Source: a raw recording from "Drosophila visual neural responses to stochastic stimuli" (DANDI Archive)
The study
The authors alter ion channel expression in single cell types of the fly's motion-detection circuit and ask how the timing of the inputs to the direction-selective T4 and T5 cells relates to speed tuning. Mi1 neurons are excitatory medulla inputs to T4.

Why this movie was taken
It is one of many recordings collected to measure the responses of circuit neurons to visual stimuli, in control and manipulated flies. This one is a control female with no manipulation listed (Mi1_GC6f). Mi1 neurons in the optic lobe of the living fly express GCaMP6f (grey, brighter when calcium rises), imaged by two-photon microscopy at 930 nm. One panel; no structures are labelled. The clip is an excerpt (raw frames 2529-3308 of 10105), four raw frames averaged per movie frame, about 0.31 s apart, 0 to 59.69 s from clip start, assuming the stated 13 Hz. Averaging hides faster changes. Contrast is fixed, with slight smoothing and 2x enlargement. Stored frames appear motion-corrected, so black margins and jumps can occur; 8 raw frames were shifted back. Horizontal stripes or uniform flicker are probably stray stimulus light. The scale is not recorded, the picture may be rotated or mirrored, and the stimulus shown is not stored. The clip was not chosen for its content and may be uneventful.

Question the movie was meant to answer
Does the calcium signal of Mi1 neurons in a control fly change over time during a visual-stimulus session, and if so, where and how fast?

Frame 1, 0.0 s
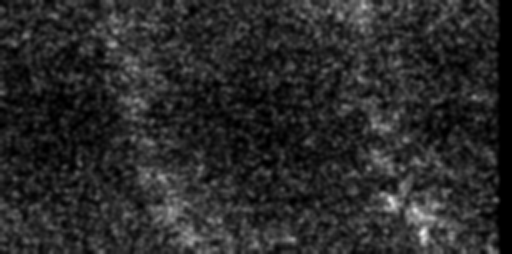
Mi1 neurons repeat once per column across the fly's medulla, so each one samples roughly one point in visual space. In other work, photoreceptor signals reach Mi1 largely through L1, whose glutamate inhibits it. Brightening hyperpolarizes L1 and relieves that inhibition, so Mi1 depolarizes to light increments. Its cholinergic terminals in layer M10 then excite T4 dendrites, which compare Mi1 with faster or slower neighbouring inputs to extract motion direction. Depolarization opens voltage-gated calcium channels, and GCaMP6f reports the resulting calcium with a lag of its own, so the session probes when and where these neurites respond. This unmanipulated fly gives the baseline timing against which channel changes can be judged.

At this moment Mi1 calcium is low in most of the neurites, which form two broken, roughly parallel bands separated by a dim gap. The bands probably represent arbors in two medulla layers, perhaps M1 or M5 and M9/10, with thin connecting axons too faint to resolve; which band is which cannot be told. Patches along each band may be single-column arbors. A few patches at one end of one band are brightest, either because calcium is higher there or because those arbors hold more indicator or lie better in focus. One frame cannot separate activity from resting fluorescence.

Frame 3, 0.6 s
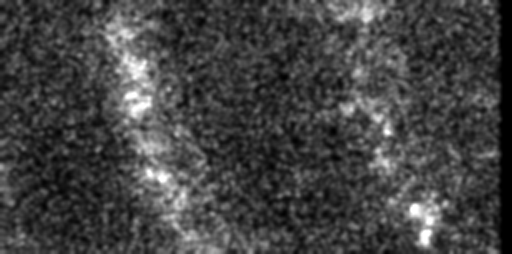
Calcium rises in many Mi1 neurons at once. After little change by 0.3 s, GCaMP6f signal climbs within the next averaged frame, about 0.3 s, along nearly the whole length of the previously dimmer band and more modestly in the other. Several separate patches, probably arbors of different columns, brighten together with no visible order, as expected if a light increment reached many points of the visual field nearly simultaneously and relieved L1 inhibition. The stimulus is not stored, so that cause is inferred.

The gap between the bands nearly doubles in brightness in the same step, probably from stray stimulus light plus some scattered fluorescence. Its gain is only about a quarter of the responsive band's, so stray light cannot explain most of the rise. The unequal gain of the bands may reflect more calcium entry in one layer's arbors, or differences in indicator.

The brightest cluster does not act as one unit. Its arbors farther from the gap brighten, while the arbor nearest the gap dims in this frame, so that arbor probably receives different input. The true onset may be faster than this averaging shows.

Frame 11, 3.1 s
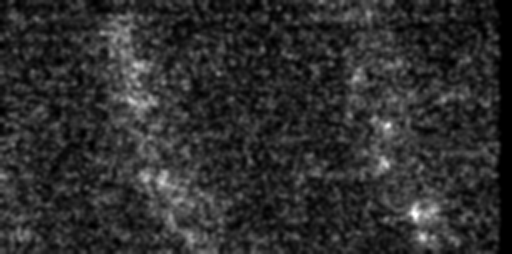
Mi1 calcium falls, rises again and falls once more, so the response at 0.6 s was transient. In the more responsive band, GCaMP6f signal stays fairly high at 0.9 s, is clearly lower from 1.2 to 1.8 s, and recovers along most of the band by 2.2 s. It then declines to about half of that peak by 3.1 s, still above its starting level. Arbors of different columns again brighten together, as expected if they share an input, though two rises cannot establish a rhythm.

The last decline begins near 2.5 s, just as stray light changes from irregular bands to fine, regular stripes of nearly constant brightness. The display has therefore probably switched from a flickering pattern to a steady field. In other work, Mi1 calcium rises transiently to a light step and settles to a plateau within about 2 s [PMC6845231], so loss of increments or adaptation fits better than darkness. Calcium channels then close, pumps and exchangers clear calcium, and the indicator's unbinding limits how fast the fall can appear.

The other band changes less. In its brightest cluster, the gap-side arbor is strongest from 1.2 to 1.5 s and fades from 2.2 s, while its neighbours farther from the gap peak around 1.8 to 2.2 s. These arbors therefore follow different signals.

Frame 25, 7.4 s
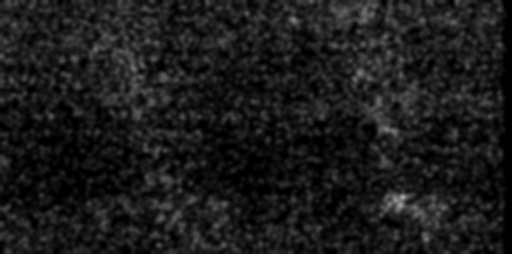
Mi1 calcium sinks to a low level across both bands and stays there. GCaMP6f signal in the more responsive band keeps falling through 3.7 s, is barely above background by 4.6 s and shows only small fluctuations through 7.4 s.

A likely cause is the steady field that seems to have replaced the flicker near 2.5 s. Stray light stays even and finely striped through 7.1 s and is not clearly dimmer than its earlier average, so a dark stimulus is unlikely. Without fresh light increments, Mi1 probably relaxes toward rest. In other work, glutamate-gated chloride channels are needed for Mi1's ON response, but GABA receptors also contribute and removing the glutamate channel from Mi1 alone does not abolish it [PMC6845231]. The restraint on Mi1 here therefore need not come from L1 alone. Seconds of dimness outlast GCaMP6f's decay, so indicator kinetics alone cannot explain it.

The cluster in the other band also fades by 5.2 s. At 7.4 s the display probably changes again, because stray light dims and becomes uneven. In that frame the cluster's gap-side arbor begins to brighten while the rest of both bands stays low, so its signal is again distinct from that of its neighbours.

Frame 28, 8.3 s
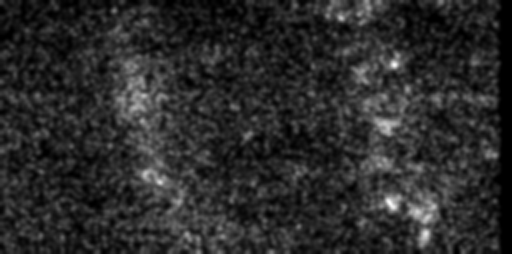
Mi1 calcium begins to rise again in both layers, about half a second after the display seems to have changed. GCaMP6f signal stays faint at 7.7 s, apart from one brightening arbor in the cluster. By 8.0 s arbors along both bands are brighter. Part of that step is a general background lift, from stray light, but at 8.3 s the gap has darkened again while the arbors stay bright, so light alone cannot explain it. The irregular stray light suggests that flicker has resumed; its light increments could lower L1's glutamate release and let Mi1 depolarize.

Unlike at 0.6 s, the band with the cluster gains about as much as the other, and its separate arbors become clear. Different layers or columns may therefore be driven to different degrees, although a small focus change could add to the sharpness.

Within the cluster, the gap-side arbor leads at 7.7 s while stray light is dim, the neighbours farther from the gap dominate at 8.0 s as stray light jumps, and both are bright at 8.3 s. They are therefore probably distinct arbors with different input, and the leading one may prefer light decrements or look at another part of the display.

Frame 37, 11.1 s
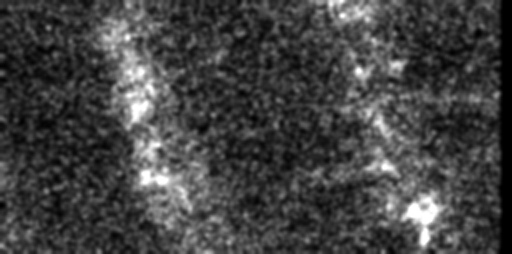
Mi1 calcium rises strongly across many columns, after a weaker, uneven recovery. The first rise, at 8.3 s, is not sustained: GCaMP6f signal in the more responsive band sinks again by 9.5 s, climbs through 9.8 and 10.2 s, and drops at 10.5 s. By 11.1 s it is well above all of these levels along most of the band, and separate arbors stand out while much of the gap stays dark. That pattern favours calcium entry over stray light. A larger or longer light increment within the flicker, relieving L1 inhibition, is a probable cause.

In the other band, the gap-side arbor of the cluster dims modestly between 9.2 and 10.2 s while its neighbours strengthen, and it recovers by 10.8 s. The columns therefore probably receive different local input, since the two arbors lie too close together for a general change to separate them easily. A faint process reaching from this band into the gap at 10.2 and 11.1 s may be an Mi1 axon linking the layers.

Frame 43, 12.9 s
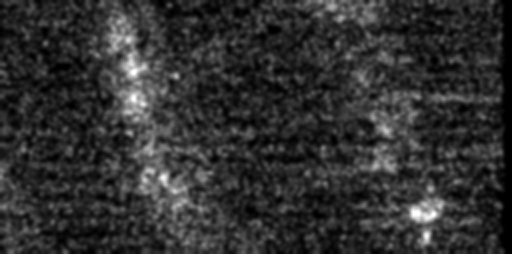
Mi1 calcium falls and rises again as another transient shared across columns, reaching its highest level so far. In the more responsive band, GCaMP6f signal drops from 11.4 s, is lowest at 11.7 s, partly recovers through 12.3 s and jumps at 12.6 s before nearly halving at 12.9 s. At 12.6 s the arbors brighten far more than the gap, so stray light is not the main cause.

In that same frame, stray light changes from irregular bands to fine, even stripes, as it did near 2.5 s. The display has therefore probably returned to a steady field about 5 s after the flicker resumed. The peak could be a response to the last increments or to the switch itself, and the fall then reflects the end of that drive. The cluster's gap-side arbor does the opposite, losing about half its signal at 12.6 s as the other arbors peak.

The faint process in the gap recurs in the same place through 12.6 s, strengthening the axon reading. Another leaves the cluster's band on its far side, even without obvious stripes. It may run toward another Mi1 arbor layer or toward the cell bodies. In another control fly with a similar layout, labelled cell bodies lie beyond the opposite band, so the layer identities stay open.

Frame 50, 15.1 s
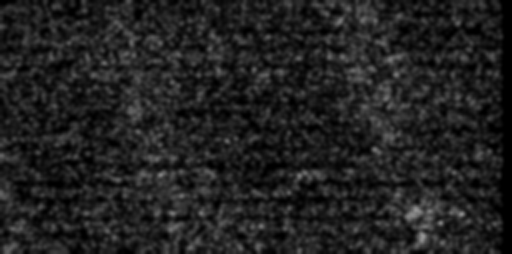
Mi1 calcium runs down across both layers and returns to a low state much like that around 5 s. In the more responsive band, GCaMP6f signal keeps losing roughly a third of its remaining level per averaged frame until about 13.8 s, then changes little until the arbors barely exceed background at 15.1 s. This smooth decay fits calcium entry stopping, clearance by pumps and exchangers, and GCaMP6f's own unbinding.

Stray light stays finely striped and even throughout, and is not dimmer than its average during the flicker. The low state is therefore more likely a return to rest under a steady field than suppression by darkness. The same pairing of steady light and low calcium occurred from about 3 to 7 s.

The other band changes less and ends slightly more visible than its partner, consistent with higher resting fluorescence there. Its cluster nevertheless loses most of its signal by 14.8 s, so calcium contributed much of that brightness.

No clear rebound appears at 14.2 or 14.5 s, which argues against a light increment repeating every 1.5 s.

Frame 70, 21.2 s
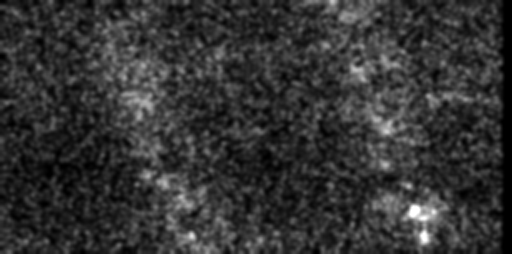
Mi1 calcium stays low until about 18.5 s, then rises across many columns in both layers with fast steps. GCaMP6f signal is near background through 18.5 s and first lifts at 18.8 s. After a dip at 19.1 s, it climbs to a clear transient peak at 19.7 s, when arbors along both bands stand out against a dark gap. It falls back by 20.0 to 20.3 s, then fluctuates at a raised level through 21.2 s. Part of the brightness at 21.2 s is background light. Light increments that repeatedly release Mi1 from L1 inhibition are a probable cause.

The display probably changed about a second before this rise: stray light turns from even stripes to irregular bands at 17.5 s, 10 s after the previous such change. The tissue also jumps in that one frame and half the view is lost, so nothing can be read from it.

The cluster's gap-side arbor lights up at 17.8 s, is strong at 18.2 s while stray light is dim, and peaks again at 19.1 s when the rest is weaker. Its neighbours farther from the gap join from 19.4 s. The same sequence opened the previous flicker, which favours a stimulus-driven difference between columns over a chance focal shift.

The far-side process reappears at 21.2 s, supporting a real neurite.

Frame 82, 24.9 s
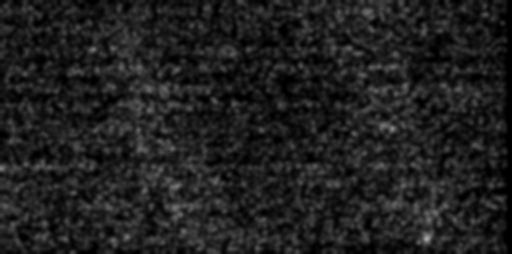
Mi1 calcium dips, makes one sharp rise shared by both layers, and then falls into a third low period. With the gap much darker at 21.8 s, arbors in both bands still stand out, but GCaMP6f signal is lower than at 21.5 s. It then roughly doubles along the responsive band between 22.5 and 22.8 s, the strongest moment since 12.6 s. The other band and the cluster's far arbors peak in the same frame, so the layers do not part.

By 23.1 s the peak has already lost about half its height in the responsive band, with a similar loss in the other band, and most is gone by 23.4 s. A slower tail reaches near background by 24.3 to 24.9 s. The early fall is compatible with calcium entry stopping abruptly and GCaMP6f decaying.

Stray light becomes evenly striped between 22.2 and 22.8 s, so flicker probably gave way to a steady field just as the peak occurred, as near 12.6 s. The peak may answer the final increments or the switch itself, and Mi1 then relaxes without new increments. The cluster's gap-side arbor again behaves differently: it is strong at 21.8 s, when stray light is dimmest, and drops by about half at 22.8 s while the others peak.

The far-side process persists at 21.8 s without obvious stripes, further supporting a real neurite.

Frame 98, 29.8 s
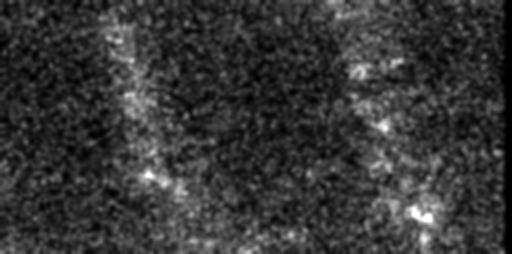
Mi1 calcium stays low for about three more seconds, then rises across many columns in both layers. GCaMP6f signal remains weak through 28.0 s, with only faint arbors in the cluster's band. Both bands lift together by 28.3 s, then build through 28.9 and 29.5 s to a higher level at 29.8 s. The gap brightens much less than the arbors, so stray light cannot explain this. Renewed light increments, lowering L1's glutamate release and letting Mi1 depolarize, are a probable cause.

The display probably switched first: stray light loses its fine, even stripes near 27.4 s and becomes irregular, about a second before the general rise. For a third time, the cluster's gap-side arbor is prominent early in the recovery, from 27.4 to 28.6 s, while stray light is mostly dim. Its neighbours farther from the gap dominate by 29.8 s. A repeated stimulus sequence that drives this column differently is therefore more likely than a focal shift.

The low periods now fall near 5, 15 and 25 s, and each coincides with even, striped stray light. That spacing fits a cycle of about 10 s in which roughly 5 s of flicker alternate with 5 s of steady light, so the calcium cycle is probably stimulus-driven.

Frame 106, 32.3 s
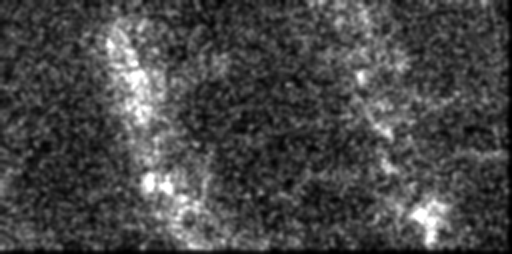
Mi1 calcium climbs in steps to a strong peak in the responsive band, while the other layer changes less. After a modest dip near 30.5 s, GCaMP6f signal builds along the band to a first peak at 31.4 s, drops at 31.7 s, rises most at 32.0 s and peaks at 32.3 s. Stray light lifts sharply along with the 32.0 s rise, but the arbors gain far more than the gap, so it cannot explain most of the change. Successive light increments within the flicker, each relieving L1 inhibition, could build calcium this way.

Near the cluster's end of that band, a few arbors brighten at 31.4 s and resolve as two distinct spots at 32.3 s, probably neighbouring columns. In the other band, the cluster's arbors farther from the gap stay bright throughout, and calcium entry may differ between layers. The gap-side arbor moves the other way: it is strongest at 31.7 s, when the rest dips, and weak at 32.0 s as the others climb. Its input therefore probably has a different phase or polarity.

The tissue shifts slightly late on, so a focus change may add to the final sharpening. Raised calcium near 11, 22 and 32 s fits the roughly 10 s stimulus cycle inferred from stray light.

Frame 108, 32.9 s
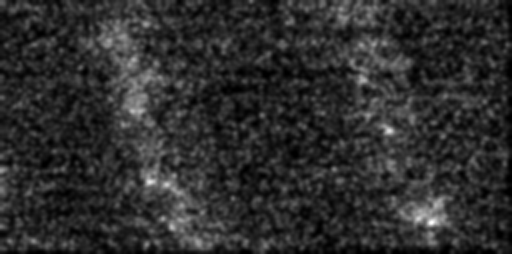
Mi1 calcium falls quickly from its peak across many columns, so the strong rise at 32.3 s was brief. GCaMP6f signal drops along the responsive band by 32.6 s and again by 32.9 s, leaving the arbors at less than half their peak but still above background. A loss within about 0.6 s is compatible with calcium entry stopping and GCaMP6f decaying, and it resembles the falls after 12.6 and 22.8 s.

The fall begins in the frame where stray light turns from irregular bands to fine, even stripes, 10 s after the previous such change. The probable cause is therefore that flicker ended and a steady field replaced it. Without further increments, inhibition driven through L1 can return or the response can adapt, while pumps and exchangers clear the calcium.

The gap also darkens by 32.6 s, so the peak included some background light, but the arbors lose much more. The two neighbouring spots fade almost in place, supporting real, separate arbors and arguing against a large sideways shift.

The other band and its cluster dim over the same two frames, so calcium is probably falling in both layers. Fainter arbors are harder to resolve in the noise, so their blurred look need not mean a loss of focus.

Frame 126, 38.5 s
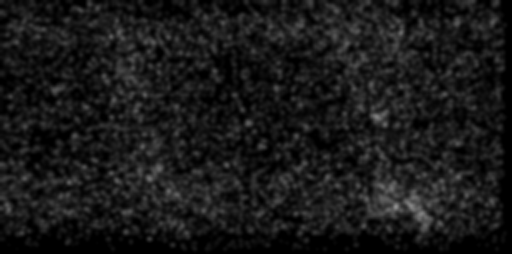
Mi1 calcium stays low across many columns for most of this interval, a fourth low period. The fall that began at 32.6 s continues: by 33.8 s GCaMP6f signal is weak in both bands, and the responsive band remains close to background through 38.5 s. This far outlasts GCaMP6f's decay. Stray light stays even and striped through about 37.2 s, so Mi1 is probably at rest under a steady field that gives it no effective increments.

At 37.5 s stray light dims and turns irregular, so flicker has probably resumed, again about 10 s after the last time. The cluster's gap-side arbor brightens in that same frame while the responsive band does not. Over the next second stray light is mostly dim and the other arbors stay low. By 38.5 s the gap-side arbor has weakened and a neighbour farther from the gap is visible again.

This order has now occurred near 7.5, 18, 28 and 37.5 s, each time as the flicker begins. A wide motion-correction margin appears only at 38.5 s, after the arbor has brightened, so in-plane movement is unlikely to have caused it. An arbor with opposite light preference, a receptive field on another part of the display, or another labelled cell type could explain it.

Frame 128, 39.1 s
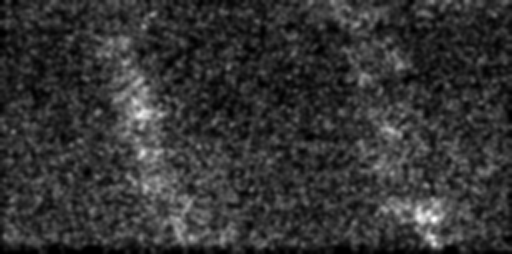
Mi1 calcium rises again across many columns in both layers, ending the fourth low period within about 0.6 s. By 38.8 s arbors are brighter along both bands, but the gap doubles too, so stray light contributes to this first step. By 39.1 s GCaMP6f signal climbs further along the responsive band with no matching rise in the gap, which favours calcium entry. The lift in stray light after a dim second is direct evidence that the display brightened. A light increment could thus have released Mi1 from L1's glutamate and opened its calcium channels, with GCaMP6f's own rise setting part of the delay.

The other band gains less, and separate arbors reappear along it. In its cluster, the neighbours farther from the gap now dominate, completing the order seen in earlier recoveries: the gap-side arbor is favoured while the display is dim, and the rest follow when it brightens.

The tissue also shifts over these frames, so the size of the calcium rise is uncertain. The timing nevertheless follows the renewed flicker by a little over a second, as in earlier cycles, which favours a stimulus-driven response.

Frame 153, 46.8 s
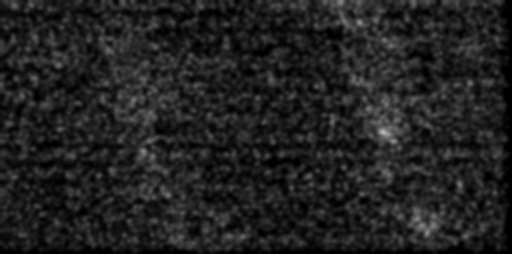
Mi1 calcium rises in several fast steps to a peak shared across columns, then collapses into a fifth low period. GCaMP6f signal in the responsive band fluctuates at a lower level from 39.4 to 40.9 s. It climbs at 41.2 and 41.5 s, dips at 41.8 s, rises again by 42.2 s and is highest at 42.8 s, mostly with a dark gap that favours calcium entry. Two neighbouring spots near the cluster's end of the responsive band stand out again, as at 32.3 s, supporting separate columnar arbors.

From 42.8 to 43.1 s both bands lose about half their signal. The other band starts lower and so looks emptier, but its fall is nearly proportional, so no clear split between layers is shown. Both are near background by 44.3 s. Stray light becomes evenly striped at about 42.5 s, so flicker probably ended just before the peak, and Mi1 then relaxed under steady light.

The cluster's gap-side arbor is strong through 42.5 s and loses about half its signal at 42.8 s while the others peak, again opposite to them.

At 46.8 s one arbor midway along the cluster's band brightens slightly while its partner band stays dim. It has high resting signal and fluctuates this much in other low periods, so this is not a general recovery.

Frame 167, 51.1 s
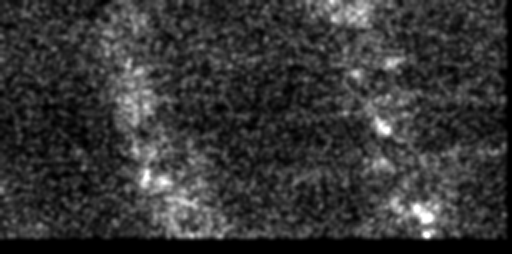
Mi1 calcium rises again across many columns in both layers, ending the fifth low period in steps. GCaMP6f signal in the responsive band stays weak through 48.9 s and jumps by 49.5 s. It slips at 49.8 s, recovers through 50.5 s and is strongest at 51.1 s. The frame at 49.2 s is displaced and partly missing, so the exact start is uncertain. The arbors stay much brighter than the gap, so stray light cannot explain this. Successive light increments, each relieving L1 inhibition, could build calcium this way. The two neighbouring spots reappear, supporting a repeatable columnar origin.

The arbor midway along the cluster's band joins the general rise. In the cluster, the gap-side arbor brightens sharply at 47.7 s, just as stray light dims and turns irregular, and leads through 48.3 s. Its neighbours farther from the gap overtake it at 48.6 s, before the responsive band follows.

The sequence again comes about 10 s after the last one and at the start of renewed flicker. The motion-correction margin is already wide before the arbor brightens and stays wide through the handover, so in-plane brain displacement does not track it. A stimulus-driven difference between columns is the better explanation.

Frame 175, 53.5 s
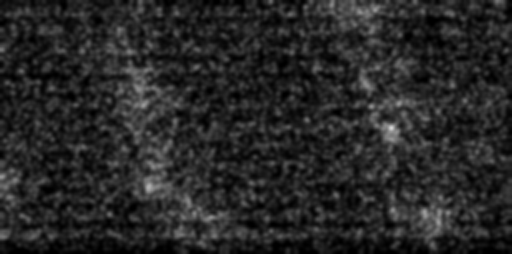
Mi1 calcium reaches a higher peak across many columns, then collapses in both layers, so 51.1 s was not the top of this rise. GCaMP6f signal slips slightly in the responsive band at 51.4 s, then jumps between 52.0 and 52.3 s, most clearly in the two neighbouring spots. Stray light lifts in the same step, but the arbors gain far more than the gap, favouring calcium entry, probably as another light increment relieves L1 inhibition.

After little change at 52.6 s, about a third of the signal is lost by 52.9 s and more than half by 53.2 s. The fall follows a switch of stray light to even stripes at 52.6 s, so flicker probably ended and Mi1 lost its increments; calcium entry then stops and GCaMP6f decays. The motion-correction margin shrinks only at 53.2 s, after the fall is well under way, so displacement cannot have started it, though it may exaggerate the last part.

The cluster's gap-side arbor again falls early, already fading at 52.6 s while the others remain high. The arbor midway along the cluster's band and one of the two spots remain faintly visible at 53.5 s. The peak again falls at the end of a flicker period, as in the earlier cycles.

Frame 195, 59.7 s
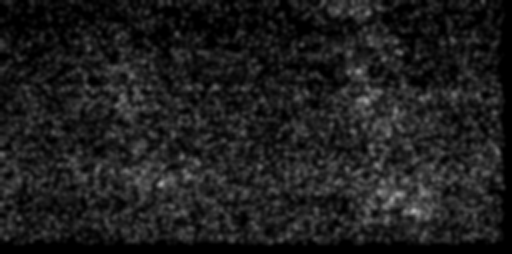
Mi1 calcium stays low across most columns for a sixth quiet period, with at most the start of a recovery at the end. GCaMP6f signal in the responsive band fades close to background by 55.7 s and remains weak at 59.7 s, far longer than the indicator's decay. Stray light is even and striped until about 57.2 s, so Mi1 probably rests under a steady field without effective increments. The modest lift from 57.5 to 58.2 s includes the gap, so stray light explains much of it. The arbor midway along the cluster's band loses its prominence by 55.7 s.

At 57.5 s the stripes disappear, and stray light soon becomes irregular, so flicker has probably begun again, 10 s after the last start. In the cluster, the gap-side arbor stays weak while stray light is raised at 58.2 s. It brightens at 58.5 s as the light dims, dominates at 58.8 s and is only slightly stronger than its neighbours at 59.7 s. Brightening in dim light and not in bright light supports an opposite light preference or a different view of the display.

The responsive band has not followed by the end, so a general Mi1 response is not shown. Earlier cycles needed about a second or more, often with a brightening display, before the bands rose.

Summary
Mi1 neurons, one per medulla column, carry light-increment signals to T4. In other work, brightening lowers L1's inhibitory glutamate and lets Mi1 depolarize, although GABA also contributes to Mi1's ON response [PMC6845231]; calcium then enters and GCaMP6f brightens. Here two bands of neurites, probably arbors in two medulla layers, fluoresced in shared swings across columns. High periods ran from before 0.6 to about 3 s and around 8–13, 19–23, 28–33, 39–43 and 49–53 s, with top peaks at 2.2, 12.6, 22.8, 32.3, 42.8 and 52.3 s. Low periods fell around 5, 15, 25, 35, 45 and 55 s. Stray light kept the same 10 s schedule: about 5 s of irregular flicker, then 5 s of even stripes. Calcium rose roughly 0.5–1.5 s after most flicker periods began, peaked within about a frame of their end, and then fell. The slow cycle is therefore probably stimulus-driven. Mean structure in the lows matched that in the highs at about 0.37 of the amplitude, at fine and coarse scales alike, so focus loss does not explain it. The stimulus itself and L1's role remain inferred.

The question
Yes. Mi1 calcium signal clearly changes over time, most strongly along the responsive band and more modestly in the other layer. The bands rise and fall together (correlation 0.93). Rises can occur within one averaged frame, about 0.3 s (0.3–0.6, 12.3–12.6, 22.5–22.8 s). After each peak at the end of a flicker period, the signal falls to half or less within about 0.6–0.9 s. Slower swings recur about every 10 s: compare 12.6 s with the near-background 15.1 and 24.9 s. The lows are not darker: stray light then is close to its average during flicker. Without the stimulus, neither response latency nor visual tuning can be measured, and averaging hides true onsets.

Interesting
First, the cluster's gap-side arbor does not follow its neighbours. It brightens first as each flicker period begins (7.4, 17.8, 27.4–28.3, 37.5, 47.7 and 58.5 s), often while stray light is dim, and fades as the others peak at the end. Within flicker its correlation with the responsive band is 0.10, against 0.79 for its neighbours, and it is weaker when stray light is brighter (correlation −0.5). The pattern is fairly certain; its cause is not. It may look at another part of the display, be driven by an antagonistic surround, or belong to another labelled cell type with OFF preference. Local light and dark flashes with single-cell labelling would separate these.

Second, the layers differ in size of response but not clearly in timing. The responsive band gains more in fast peaks, while both bands halve together after 22.8 and 42.8 s. Calcium entry may differ between compartments of one Mi1 cell, but unequal indicator or resting fluorescence is about as likely. Sparse labelling with a reference label would test this.

Third, the largest peak of each flicker period came within about a frame of its end. The last increments, build-up over the flicker, or the step to a steady field could produce it; I hold none with confidence. Recording the display output alongside faster imaging would decide.

